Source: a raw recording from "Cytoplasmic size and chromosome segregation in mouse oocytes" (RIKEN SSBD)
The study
The authors artificially halve or double the cytoplasm of mouse oocytes, film them alongside controls through meiosis I, and ask whether cytoplasmic size affects the spindle, which has no centrosomes, and the chromosomes.

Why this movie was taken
It is one of many recordings made to compare oocytes of different cytoplasmic size; the file name links it to Figure 1C. Whether this oocyte is a control, halved or doubled was not recorded, nor was its stage at the first frame. Left: confocal fluorescence, a maximum projection of 11 planes 4 µm apart. The archive names no markers; green (EGFP channel) is probably spindle microtubules and magenta (mCherry channel) probably chromosomes, both inferred. Right: transmitted light, middle plane only. The field is 53 µm wide (0.119 µm per pixel) and does not show the whole cell. There are 162 frames, about 5.17 min apart, from 0 to 831.9 min; 20 are missing and black. Whole-field jumps are probably the microscope re-centring. Images are smoothed with fixed contrast, so a weak channel may show mostly background; bleaching is uncorrected. The projection hides depth. It was not chosen for what it shows and may be uneventful.

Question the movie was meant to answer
How do the green and magenta signals change in shape, arrangement and position over time, and does the oocyte divide during the recording and, if so, when and how?

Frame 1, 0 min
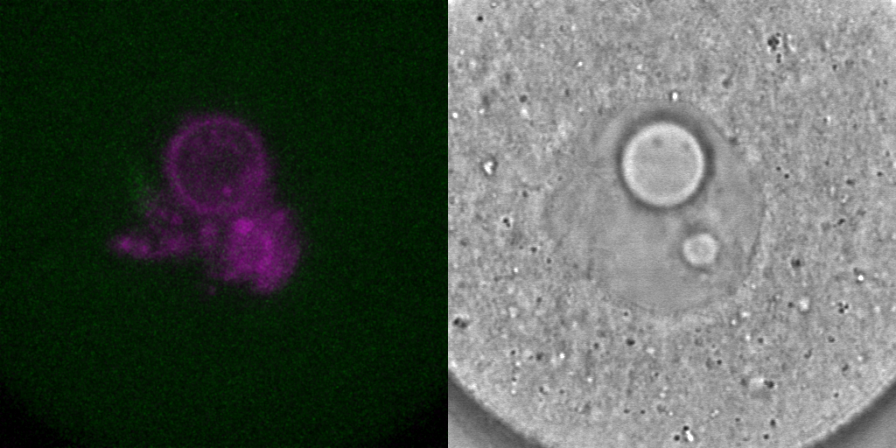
This is a fully grown mouse oocyte held in prophase I, its nucleus (the germinal vesicle) still intact: in transmitted light a smooth-edged, organelle-free nucleus about 26 µm across sits within granular cytoplasm. It contains a large nucleolus of about 10 µm and a smaller one. The probable chromosome marker forms a rim around the large nucleolus and dense patches beside it, resembling the surrounded-nucleolus state that, in other work, marks oocytes competent to mature. The chromatin is not yet resolved into separate bivalents.

The oocyte has no spindle: the probable microtubule marker is dim through the cytoplasm and dimmer still in the nucleus, whose intact envelope probably keeps it out. One compact focus beside the nucleus stands well above this background, at about 1.6 times the cytoplasmic signal. It is probably a microtubule-organizing centre at the nuclear surface.

Normally, rising CDK1 activity dissolves the nuclear envelope and the chromosomes condense. Without centrosomes, many acentriolar organizing centres and chromosome-driven nucleation then build a microtubule ball that becomes bipolar. The bivalents align, the spindle moves to the cortex, and homologues separate as a small polar body is extruded.

The experiment asks whether cytoplasmic volume alters this, perhaps by diluting nuclear factors or supplying more spindle material. This oocyte's size class was not recorded. The curve of its visible edge fits a cell about 72 µm across, close to an ordinary mouse oocyte, so it is probably not halved.

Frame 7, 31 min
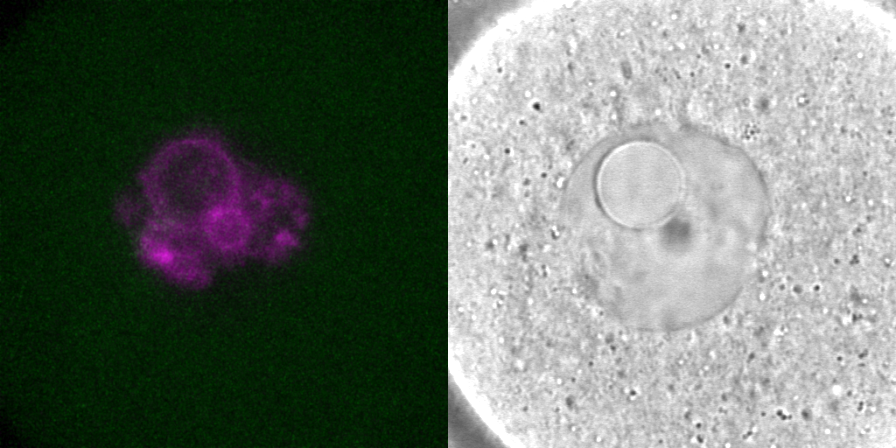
The oocyte is still in prophase I: its nucleus keeps a sharp boundary and excludes granules, and both nucleoli persist, so germinal vesicle breakdown has not begun. The nuclear envelope is not static, though. It dents inward on one side at about 10 and 21 min, and the focus of the probable microtubule marker sits at that dent. This strengthens the suggestion of a microtubule-organizing centre at the nuclear surface. The focus persists in every frame: at 26 min it is drawn out thinly along the nuclear edge, and at 31 min it is a short bar reaching into the nuclear outline, although the nucleus looks rounder in transmitted light. In other work, dynein anchored by BicD2 stretches such centres along the envelope and BicD2 gathers at invaginations that hold them (PMC4501430). That is probably the case here, but cytoplasmic actin forces could also deform the envelope.

The chromatin still rims the large nucleolus and now clearly rings the small one, while its bright foci, probably clustered pericentromeric heterochromatin, change position between frames. Nuclear rotation and stirring could explain this. The clumpier texture might be early condensation, but no separate bivalents are resolved.

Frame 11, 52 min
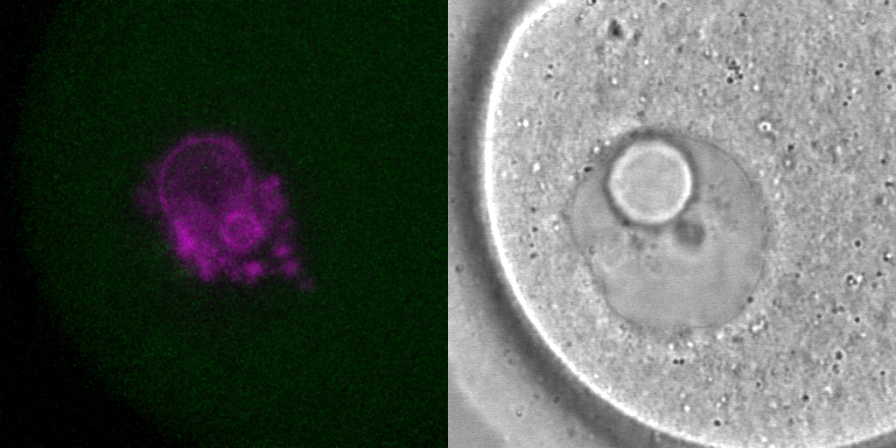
The oocyte is probably in late prophase I and approaching germinal vesicle breakdown, though its envelope still holds: a thin boundary excludes granules at 52 min, and both nucleoli persist. The chromatin is condensing, with irregular strands and lobes giving way to small separate clumps beside the small nucleolus. Some may be individual bivalents, but the projection cannot resolve them. Much of the nuclear volume away from the nucleoli stays empty of chromatin.

The nucleus deforms again at 36 and 41 min, elongating with a flattened or dented side, then rounds up, keeping a slight notch. The probable microtubule focus is bright at 36 min, as a bar reaching well into the nuclear outline at the deformed side. By 47–52 min it is dimmer and broken into patches along the nuclear edge, but it has not gone. This fits an organizing centre that pulls on the envelope and is itself being stretched apart, as described before breakdown in other work (PMC4501430), although actin forces remain possible.

From about 41 min, the nucleus also appears to approach one side of the cortex, from about 31 to 22 µm. Cytoplasmic forces may be moving it off-centre, but cell rolling or a focal shift could contribute.

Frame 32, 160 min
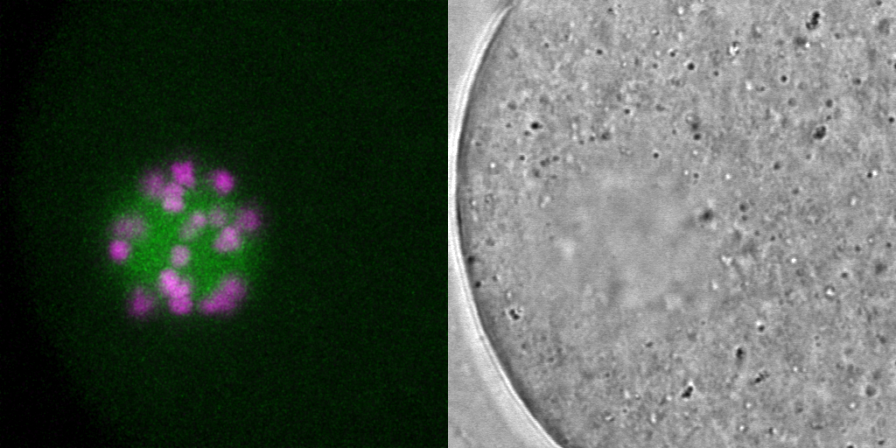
The oocyte has resumed meiosis and reached early prometaphase I, with a microtubule ball that has no evident poles yet. Germinal vesicle breakdown happened between 62 and 67 min. At 62 min the nuclear boundary and large nucleolus persist and the probable microtubule marker is still kept out. By 67 min boundary and nucleoli are gone, the marker has entered, and the chromatin has drawn into compact, much brighter clusters, consistent with CDK1-driven condensation.

Microtubule assembly follows within about 10–15 min. A bright focus touches the chromatin at 78 min, bundles run along and between the clusters at 83 min, and a mesh encloses them by 88–93 min. By 124 min the signal has strengthened and the cluster has opened into discrete bodies, probably bivalents, though overlap prevents a count of all 20. By 145–160 min they lie scattered over and around a rounded mass about 18 µm across, many at its rim. In other work, Ran-GTP and organizing centres drive this assembly, while growing microtubules and chromosome-arm motors push bivalents to the surface; that probably applies here. The assembly occupies a granule-poor zone off to one side. It comes within about 13 µm of the nearest cortex at 93–103 min and lies 18–19 µm from it by 140–160 min, a shift cell rolling could explain. There is no metaphase plate yet.

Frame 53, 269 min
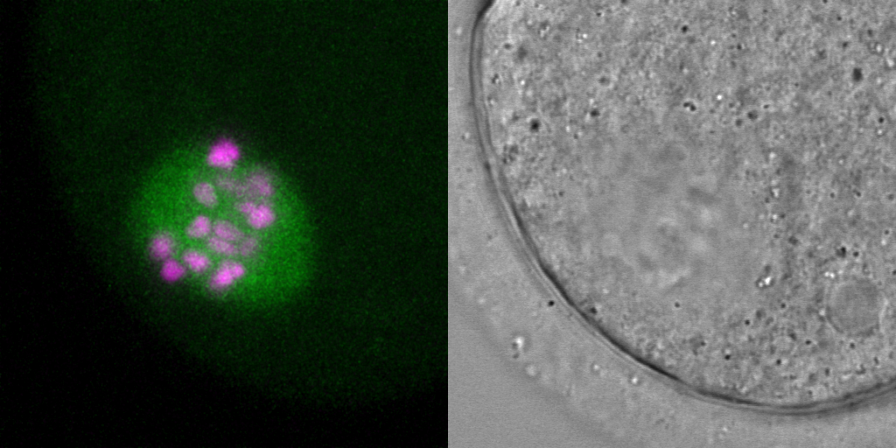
The oocyte is still in prometaphase I, and its microtubule ball is probably becoming bipolar while the bivalents sort themselves around it. Through 196 min the bivalents stay spread over the surface, moving further toward the rim. At 217 min the probable microtubule marker extends past them on opposite sides. By 248 min most form a ring around a microtubule-rich core, resembling the "prometaphase belt" described in other mouse-oocyte work, probably seen nearly along the spindle axis. At 269 min the microtubule mass is oval, about 24 µm long, with the bivalents in a loose band across its middle, as if the belt were now seen more from the side. Spindle or cell rotation could explain that switch.

Motors that sort and slide microtubules, such as kinesin-5, probably drive the elongation, while chromosome-arm motors hold bivalents outside. The poles remain broad, and several bivalents lie off the band, so alignment is incomplete. Homologues have not separated. The chromosomes lie about 14 µm from the nearest visible cortex at 269 min, against 18–19 µm at 160–171 min, so a slow approach may have begun, though cell rolling could mimic it.

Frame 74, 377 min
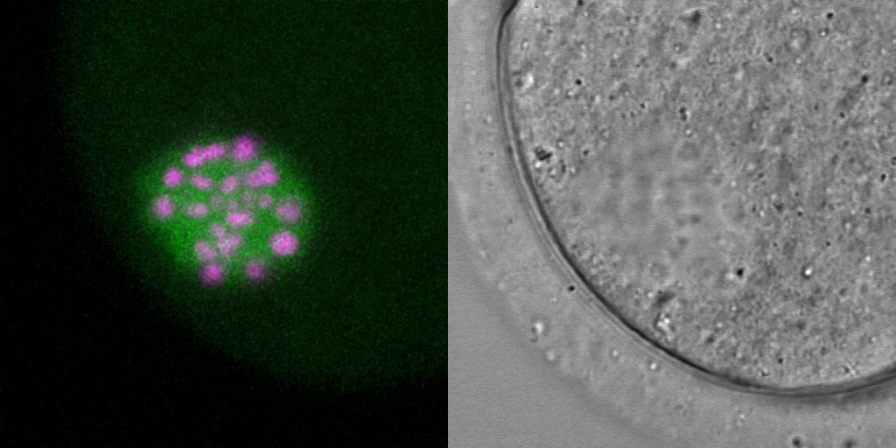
The oocyte now has a bipolar, barrel-shaped spindle and is in late prometaphase or early metaphase I. From 269 to 300 min the microtubule mass lengthens slightly, from about 24 to 25–26 µm, and by 289–305 min most bivalents form a band between two broad poles. Several look stretched along the pole-to-pole axis, probably because kinetochore fibres pull homologues toward opposite poles while chiasmata hold them together.

From 320 min the spindle probably tilts toward the viewing axis. At 341 and 377 min roughly 20 bodies spread across a rounded field about 16 µm wide, while at 362 min many appear elongated in parallel. This return to parallel order argues for a tilting plate rather than a collapsing spindle. Bivalents now fill the interior as well as the rim, suggesting the belt has become a plate, though projection could contribute.

Homologues have not visibly separated, and no polar body is seen. The chromosomes lie about 12–14 µm from the nearest visible cortex at 357–377 min, against about 15 µm at 274–320 min, a small approach that tilt or cell rolling could mimic.

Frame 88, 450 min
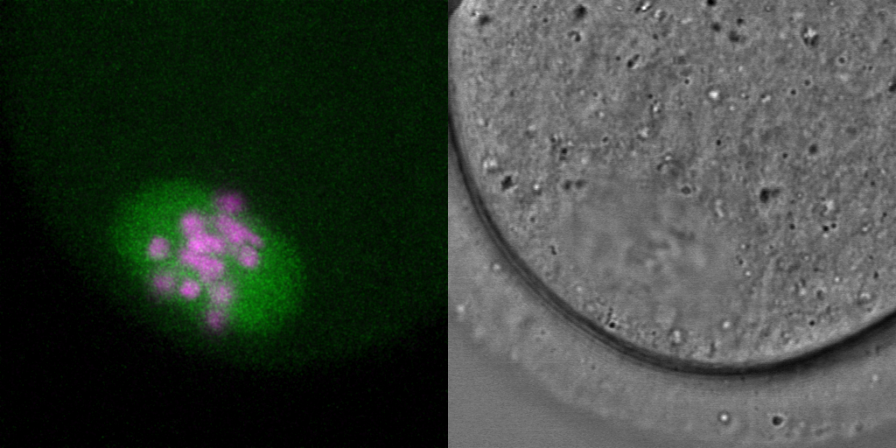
The oocyte is still in metaphase I, or late prometaphase, holding its homologues together on a bipolar spindle. From 388 min the spindle comes back into side view, about 23–26 µm long, with broad microtubule-filled poles on either side of a wide band of bivalents. This supports the earlier reading that the plate had tilted rather than collapsed.

At 403–424 min many bivalents lie stretched parallel to the pole-to-pole axis, as expected if kinetochores pull homologues apart against the chiasmata. Alignment is still imperfect: at least one bivalent stays poleward of the band from 403 min, and at 450 min several lie off it on that side. Slow correction of wrong attachments or chromosome oscillation could explain this; such stragglers may keep the spindle checkpoint active. No two chromosome sets move apart, so anaphase has not begun.

By 450 min the spindle lies roughly parallel to the nearby cortex and perhaps slightly closer, but cell rolling prevents calling this actin-driven migration.

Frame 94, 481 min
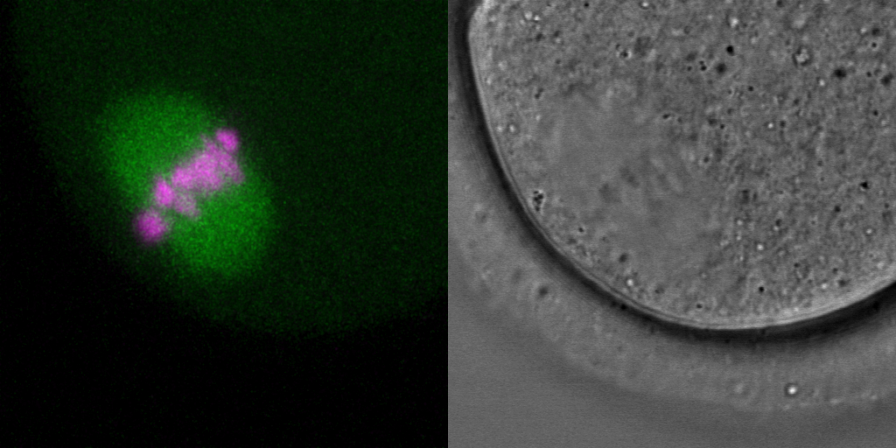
The oocyte is now in metaphase I, having gathered its bivalents into a much tighter plate at the middle of the bipolar spindle. Bivalents that lay poleward of the band at 450 min are still partly off it at 455–460 min, but by 465 min no clear straggler remains. The band is then about 6 µm thick, against roughly 10 µm at 450 min. It looks broader at 470 min, about 8 µm, and narrows again by 481 min. Because the spindle's orientation also changes, that rebroadening probably reflects tilt, and some of the earlier scatter may have too. Real congression probably also contributed, as wrong attachments were corrected and pulls toward the two poles became balanced.

The spindle stays about 25 µm long with broad poles, and at 481 min one bivalent sits at the plate's cortical edge, beyond the bright microtubules. Homologues remain together, so cohesin has probably not yet been cleaved. The spindle still lies roughly parallel to the nearby cortex, without clear further approach.

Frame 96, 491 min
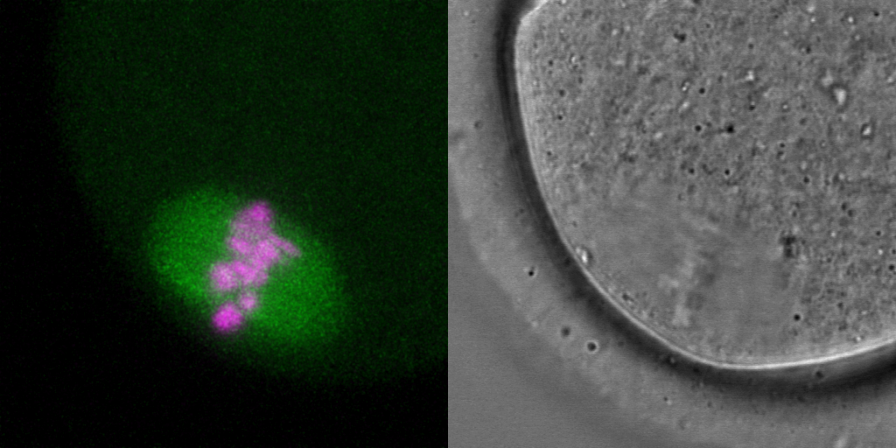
The oocyte is still in metaphase I, with its homologues joined on a bipolar spindle. At 486 min the bivalents form the narrowest plate of this stretch, a nearly straight band about 4–5 µm thick. By 491 min the band is broader and looser, individual bodies are distinguishable, and one stretched bivalent projects toward a pole. The spindle turns relative to the nearby cortex in the same step and stays roughly 25 µm long, so tilt in the projection probably explains much of the loosening. Real oscillation, as kinetochore pulls shift, could add to it. The change is not anaphase, because no two chromosome sets draw apart.

At 491 min the plate's outermost bivalent appears within about 2–3 µm of the cell edge, closer than at 481 or 486 min. In other work, actin drives the spindle to the cortex, usually pole first. Here the spindle approaches side-on, and rolling or projection could mimic movement, so one frame cannot establish migration.

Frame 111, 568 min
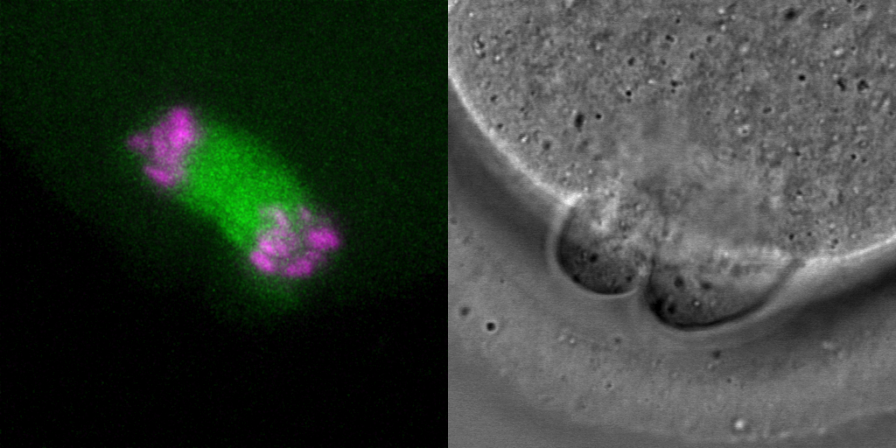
The oocyte has entered anaphase I: its homologues have separated, and its cortex is starting to shape a polar body. The plate loosens at 506–517 min and tightens to about 5–6 µm by 543 min, probably mostly through tilt. At 558 min it widens to about 8 µm, which could be tilt or the first parting. By 568 min two chromosome sets lie about 19 µm apart, so most of the separation took 10 min or less. Probably APC/C triggered cyclin B loss and separase activation, cutting arm cohesin.

The probable microtubule marker is now narrower and brighter between the sets, with little beyond them. This indicates a central spindle and suggests both poleward movement and spindle elongation. No chromosome is visibly left behind.

The smooth cortex has produced two bulges with a cleft between them, beside the spindle. Two bulges fit a spindle lying side-on to the cortex, each chromosome set probably signalling through Ran-GTP. One set lies near the base of a bulge and the other deeper, perhaps as the spindle begins rotating. Cytokinesis is incomplete.

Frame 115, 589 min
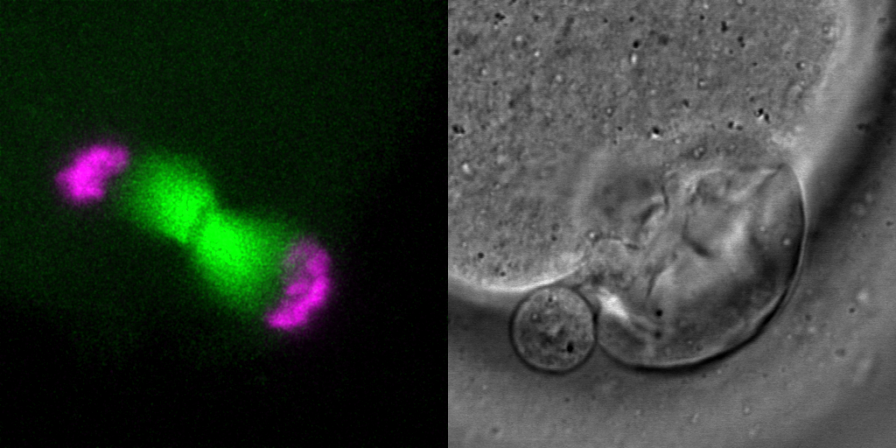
The oocyte has moved from anaphase into telophase I and is dividing unequally. The two homologue sets move from about 19 to 28 µm apart, fastest in the first 10 min, as the spindle midzone lengthens, probably by antiparallel microtubule sliding. Both sets compact, with no visible laggard.

One set ends near the outer edge of the larger bulge, the forming polar body, about 25 µm across; the other stays in oocyte cytoplasm, now farther from the cortex. The spindle thus crosses the division site, supporting the earlier suggestion of rotation. The smaller bulge rounds into a 10 µm sphere without chromosomes, probably a cortical lobe abandoned when its set moved inward; whether it is still connected is unclear. In other work on meiosis II, the protrusion over the inward-moving set likewise collapses as the spindle rotates (PMC8448345).

A thin gap in the probable microtubule marker crosses the midzone from 574 min, probably dense antiparallel overlap that excludes the marker. The midzone then pinches to about 5.5 µm, probably under an actomyosin ring, indicating an early midbody. Final separation is not shown.

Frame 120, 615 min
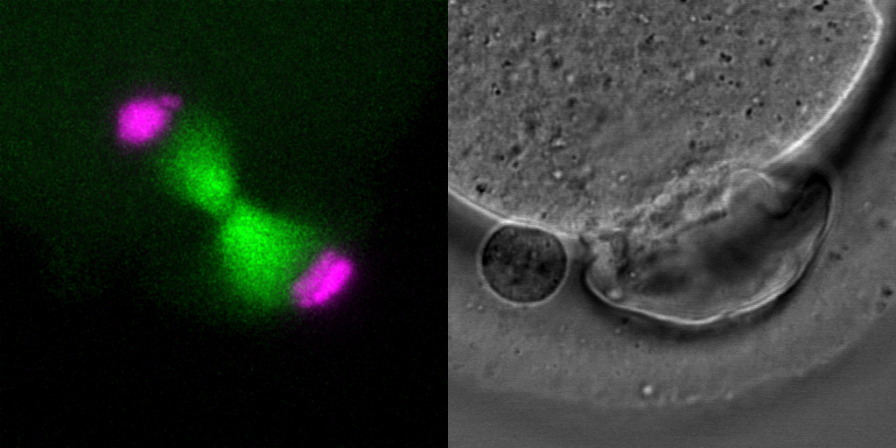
The oocyte is in late telophase I, and its dividing membrane is closing around the midbody instead of pulling the chromosome sets farther apart. The sets stay about 29 µm apart, so spindle elongation has stopped, while the midzone waist narrows from about 5.5 to 3.5 µm, probably as the actomyosin ring constricts. The marker-poor gap persists there, supporting the earlier midbody reading. Microtubules still cross the waist, so abscission is not shown.

The oocyte-side half of the spindle becomes thinner and dimmer than the polar-body half, its total marker signal falling from about 0.8 to 0.55 of the other half's. Faster microtubule loss there probably explains this, although tilt could contribute. Both chromosome sets compact further, the oocyte's into a rounded clump with a small projection, perhaps one chromosome or arm. No nucleus re-forms, as expected for oocytes proceeding directly to meiosis II.

The polar body flattens into a crescent against the oocyte, whose surface becomes smoother beside it; relaxing cortical tension or confinement by the zona could explain this. By 615 min, the chromosome-free sphere shows a gap from the polar body, but any connection to the oocyte is unresolved.

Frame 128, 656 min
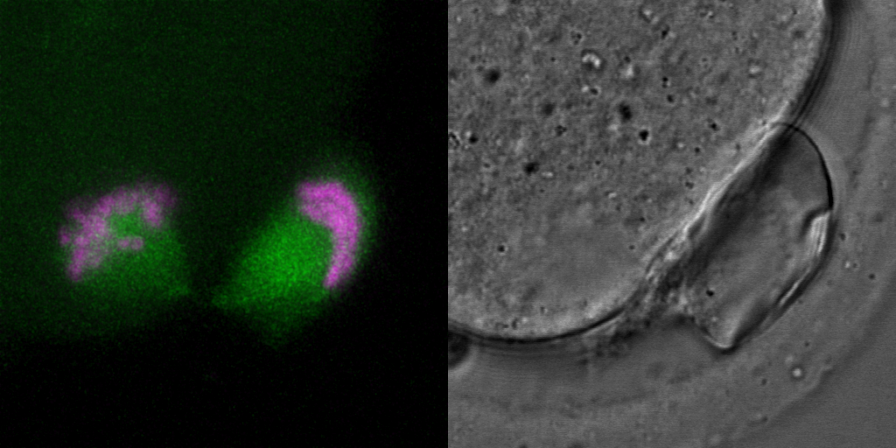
The oocyte is passing from telophase I toward meiosis II without re-forming a nucleus. Its compact chromosome clump loosens from about 630 min, and by 656 min it has become an irregular array of clumps about 14 µm across, arched around microtubule signal. Microtubules on this side broaden again toward the chromosomes between 636 and 656 min, probably as chromosome-driven nucleation and renewed CDK1 activity start the second spindle. Tilt could exaggerate the spread, and no bipolar spindle is evident yet.

The polar-body chromosomes instead bend into a smooth, continuous crescent near its outer membrane, capping a fading microtubule mass. The small cell's confinement may shape them.

The waist stays narrow through 641 min; by 656 min a gap of about 2.5 µm separates the two microtubule masses beside the cell boundary. The midzone has probably disassembled, and the smoother border suggests near-complete cytokinesis, but a thin membrane bridge or marker-poor midbody could remain. The sets sit at an angle, still about 26 µm apart, fitting a bent or broken midzone.

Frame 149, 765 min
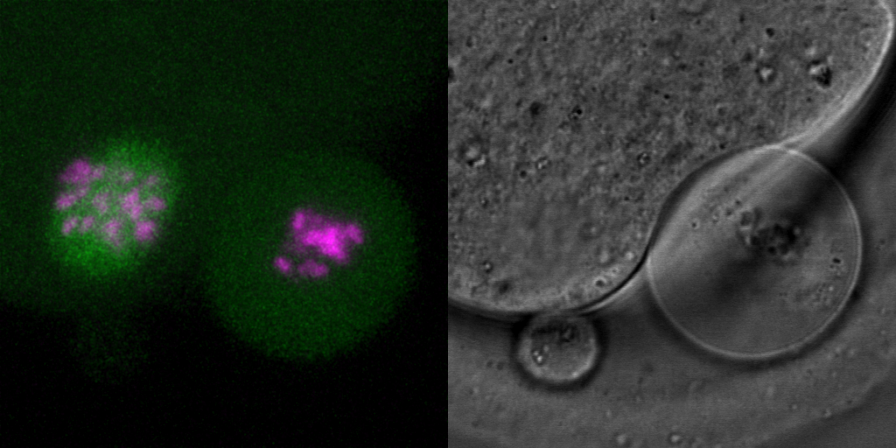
The oocyte has entered meiosis II and is assembling a second spindle without passing through interphase. At 672 min its microtubule mass is about 25 µm long, with chromosomes scattered along it and one at each end. By 713 min it looks compact and rounded, with discrete bodies, probably paired sister chromatids, over a field roughly 12–14 µm wide. This could be prometaphase II or a metaphase plate seen nearly end-on; projection cannot decide. No second division is visible.

The polar body's chromosomes first separate from their crescent into distinct bodies within weak microtubule signal, probably sharing renewed condensation. Between 729 and 734 min, a single 5 min step, the flattened cell becomes a 23 µm sphere, later about 25 µm, denting the oocyte. In the same step its peak marker signal nearly halves and becomes even, and its chromosomes clump; granules gather later. Osmotic swelling, microtubule loss and early degeneration probably explain this; retained marker argues against complete membrane rupture.

The oocyte does not share this collapse, and no microtubule bridge remains, supporting completed cytokinesis. The small chromosome-free sphere persists.

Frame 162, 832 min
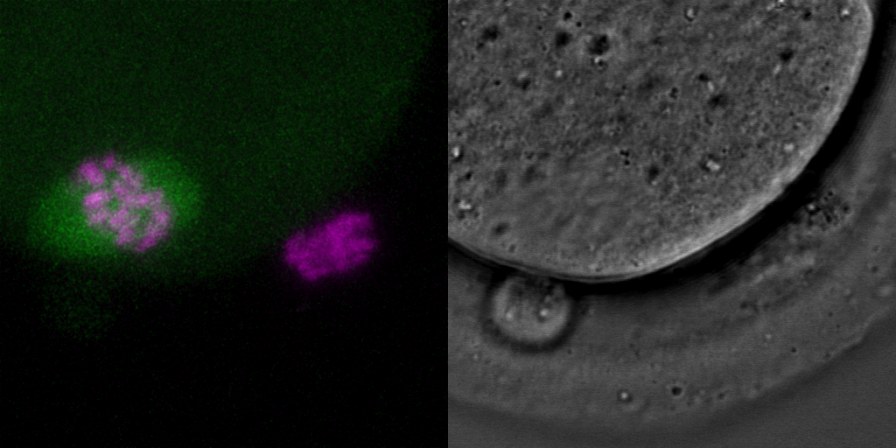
The polar body has died by lysis while the oocyte assembles a bipolar meiosis II spindle. Between 765 and 775 min the swollen polar body loses its outline and its marker signal, leaving granular debris and a bare chromosome clump. Its membrane probably burst osmotically or after degeneration, releasing soluble protein. The clump then blurs into an even, dimmer mass by 811–832 min, probably as chromatin swells without a living cytoplasm. The oocyte keeps its marker and smooth surface, and its dent rounds out, strong evidence that cytokinesis had sealed the two cells apart.

In the oocyte, chromosomes stay spread over a rounded field through about 806 min. From 816 to 832 min they form a band about 8 µm thick, with microtubule-filled poles on both sides of a spindle about 22 µm long, one pole near the cortex. Tilt into side view, congression or both could explain this. The sisters have not separated, consistent with metaphase II, where unfertilized oocytes normally arrest. The recording ends with one division completed; the small chromosome-free sphere persists.

